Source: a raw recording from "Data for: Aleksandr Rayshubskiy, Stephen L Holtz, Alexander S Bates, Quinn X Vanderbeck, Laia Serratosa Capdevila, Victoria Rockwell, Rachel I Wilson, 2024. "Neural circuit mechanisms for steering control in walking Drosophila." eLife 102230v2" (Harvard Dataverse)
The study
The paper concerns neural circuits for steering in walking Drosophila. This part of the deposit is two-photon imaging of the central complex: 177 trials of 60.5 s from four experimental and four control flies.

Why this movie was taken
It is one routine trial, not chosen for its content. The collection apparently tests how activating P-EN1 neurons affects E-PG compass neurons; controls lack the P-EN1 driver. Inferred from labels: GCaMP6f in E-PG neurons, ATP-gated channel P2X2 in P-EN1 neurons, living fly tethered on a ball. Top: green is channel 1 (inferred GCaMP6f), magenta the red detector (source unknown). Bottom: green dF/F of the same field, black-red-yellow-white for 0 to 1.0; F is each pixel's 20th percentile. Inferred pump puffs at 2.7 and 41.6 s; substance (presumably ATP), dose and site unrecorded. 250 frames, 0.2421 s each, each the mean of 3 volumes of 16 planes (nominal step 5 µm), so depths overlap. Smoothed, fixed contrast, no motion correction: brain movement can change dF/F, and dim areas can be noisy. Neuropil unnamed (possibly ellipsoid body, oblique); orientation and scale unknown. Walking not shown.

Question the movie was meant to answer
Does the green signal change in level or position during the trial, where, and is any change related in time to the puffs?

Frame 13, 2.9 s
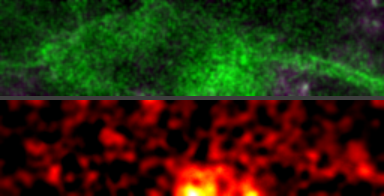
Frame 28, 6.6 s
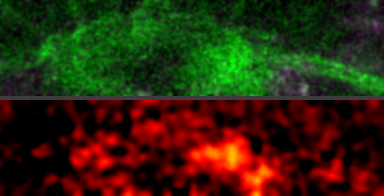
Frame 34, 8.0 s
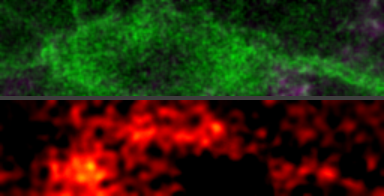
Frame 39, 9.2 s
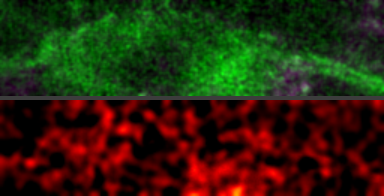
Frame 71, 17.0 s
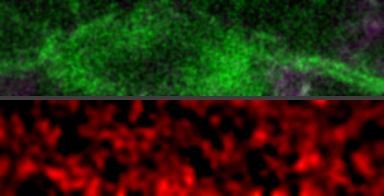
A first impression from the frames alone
Both puffs are followed by E-PG activity at the same fixed site, whatever the bump was doing before. Frames: the two puffs meet different states. Before 2.7 s the patch is silent with a weak rise in the arc and opposite limb. Before 41.6 s the patch has just collapsed and no sector is clearly active. Each puff is followed by the same result: intense calcium (dF/F near 1.0) pinned to the lowest arbors in view for about a second, at 2.9-4.1 s and 42.3-43.2 s. Established: P-EN cells are thought to shift the bump by an angular offset from its present position. Inference: a common end point suggests that ATP excites a local subset of P-EN1 cells and resets the bump to the wedges they target, rather than rotating it by a fixed angle. Caveats: the second response is slower, the edge was already slightly raised at 41.3-41.5 s, and a similar unprompted episode occurs at 26.2-26.5 s.

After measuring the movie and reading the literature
Each puff sends compass activity to one spot
After each of 15 puffs in three flies, meant to excite turn-signalling neurons, compass activity appeared at one repeatable place in that fly; the paper's Methods already say this happens, and the movies cannot show whether the activity is reset or rotated there.

What is not shown comes first. These movies cannot decide whether a puff resets the compass bump or rotates it. That needs puffs meeting a visible bump at different places. In this trial neither of two puffs met a clear bump; in fly 22 only one of eight did; in fly 23 the bump tended to be in one place beforehand. The experimenters timed puffs by hand to obtain large jumps, so starting states were selected. PEN1 activity was not imaged and the pipette could not be located.

What is seen is narrower and solid. E-PG neurons hold a bump of activity marking heading. After both puffs in this trial, activity appears at the lower edge of the same patch, within a frame for the first puff and over about three frames for the second. The two maps agree at r=0.79, and the puff-locked change is unlikely by chance (p=0.004), though the final position alone is only p=0.054. Over four experimental movies from three flies, 15 of 15 puffs give a map matching the others in that movie, and 12 of 15 rise faster than any spontaneous event at that site. In one control fly 1 of 7 match and none rises faster. In fly 23, unpuffed moments with a similar starting state led to the site in 0 of 72 overlapping windows.

Several measurements go against a strong reading. The site is visited unprompted in this trial and often in the no-puff trial of the same fly. The second puff here rises no faster than spontaneous events, and its edge was already raised. Dropping the lowest rows removes significance in this movie (p=0.15) and weakens it in fly 23 (p=0.027), but not in fly 22. Frames pool 16 planes and three volumes, and the ring leaves the field, so 'pinned to the lowest arbors' may be a bump centred out of view. Projection can exaggerate the sameness of place; it cannot create the timing.

The simplest mechanism is that a fixed pipette excites the same PEN1 cells each time and they drive the same wedges. I put a fixed-site drive at about 92%, and the local-subset reset at about 65%, mostly on the authors' word.

That word settles novelty. The Methods say the bump 'tended to jump to the same location in every trial', and Results report rare jumps in controls. The paper credits the method and the jump to Green et al. 2019, which I could not read. The first reader's suspicion of a fixed site was sound, but the authors had already stated it; only a consistency figure is added.

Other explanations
1. Fixed rotation from similar starts, chosen by manual timing: not excluded. Compatible with fly 23, and with fly 22 if the unseen bump lay in one place below the field. About 25% as an alternative to (b).
2. Coincidence with a place the bump favours: for this movie, supported by unprompted visits and p=0.054; across movies opposed by 15 of 15 and by 12 of 15 fast rises. About 3% overall; for puff 2 taken alone it cannot be dismissed.
3. Projection, averaging or field-edge effect: each frame pools 16 planes and 3 volumes, so depth is lost, motion within 0.24 s is hidden, and the cut edge forces any bump lying below to look edge-pinned. This can create the apparent exact sameness of place, but not the puff locking. Without the lowest 14 rows the match holds in fly 22 (r=0.87 and 0.83, p<0.001), weakly in fly 23 (0.65, p=0.027) and not here (p=0.15).
4. Movement or pressure artefact: estimated shift about 0.4 px or less in the listed frames of this movie, no red step; motion was not measured in flies 22 and 23. About 2%.
5. ATP acting without PEN1: the control shows no consistent map and the paper reports rare jumps in controls. About 3%, as only one control fly was opened.

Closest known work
PMC12279373 (source paper, passages opened) is the nearest: same preparation, same manipulation, same fixed end site stated in words. What is left as new is only a number for the consistency (15 of 15 puffs, r 0.79-0.96), which is not a new finding. Green et al. 2019, cited there for the PEN1/ATP method and the bump jump: not returned by searches 22, 23 or 28, not read. PMC5440168 (passages read): light activation of P-EN excites E-PG, imaged in the gall; no local ATP, no bump position. PMC10881397 (passages read): ATP/P2X2 in PFL2 neurons of the bridge; different cell type, behavioural read-out. PMC10881393 (passages read): no P2X2 match.

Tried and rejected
Withdrawn from my first draft: that fly 22 favours a fixed destination over a fixed rotation. Its pre-puff centroids mostly came from maps without a clear bump (7 of 8 at amplitude 0.30 or less), so their lack of correlation is partly noise. Angular kymographs: bump angle is unreliable because the ring is cut off. Red detector as dye marker: no consistent step, so pipette position was not recovered. Edge removal weakened the result here (p=0.15) and in fly 23 (p=0.027). PMC7688015 not in the open collection; PMC5320684 is an unrelated paper.

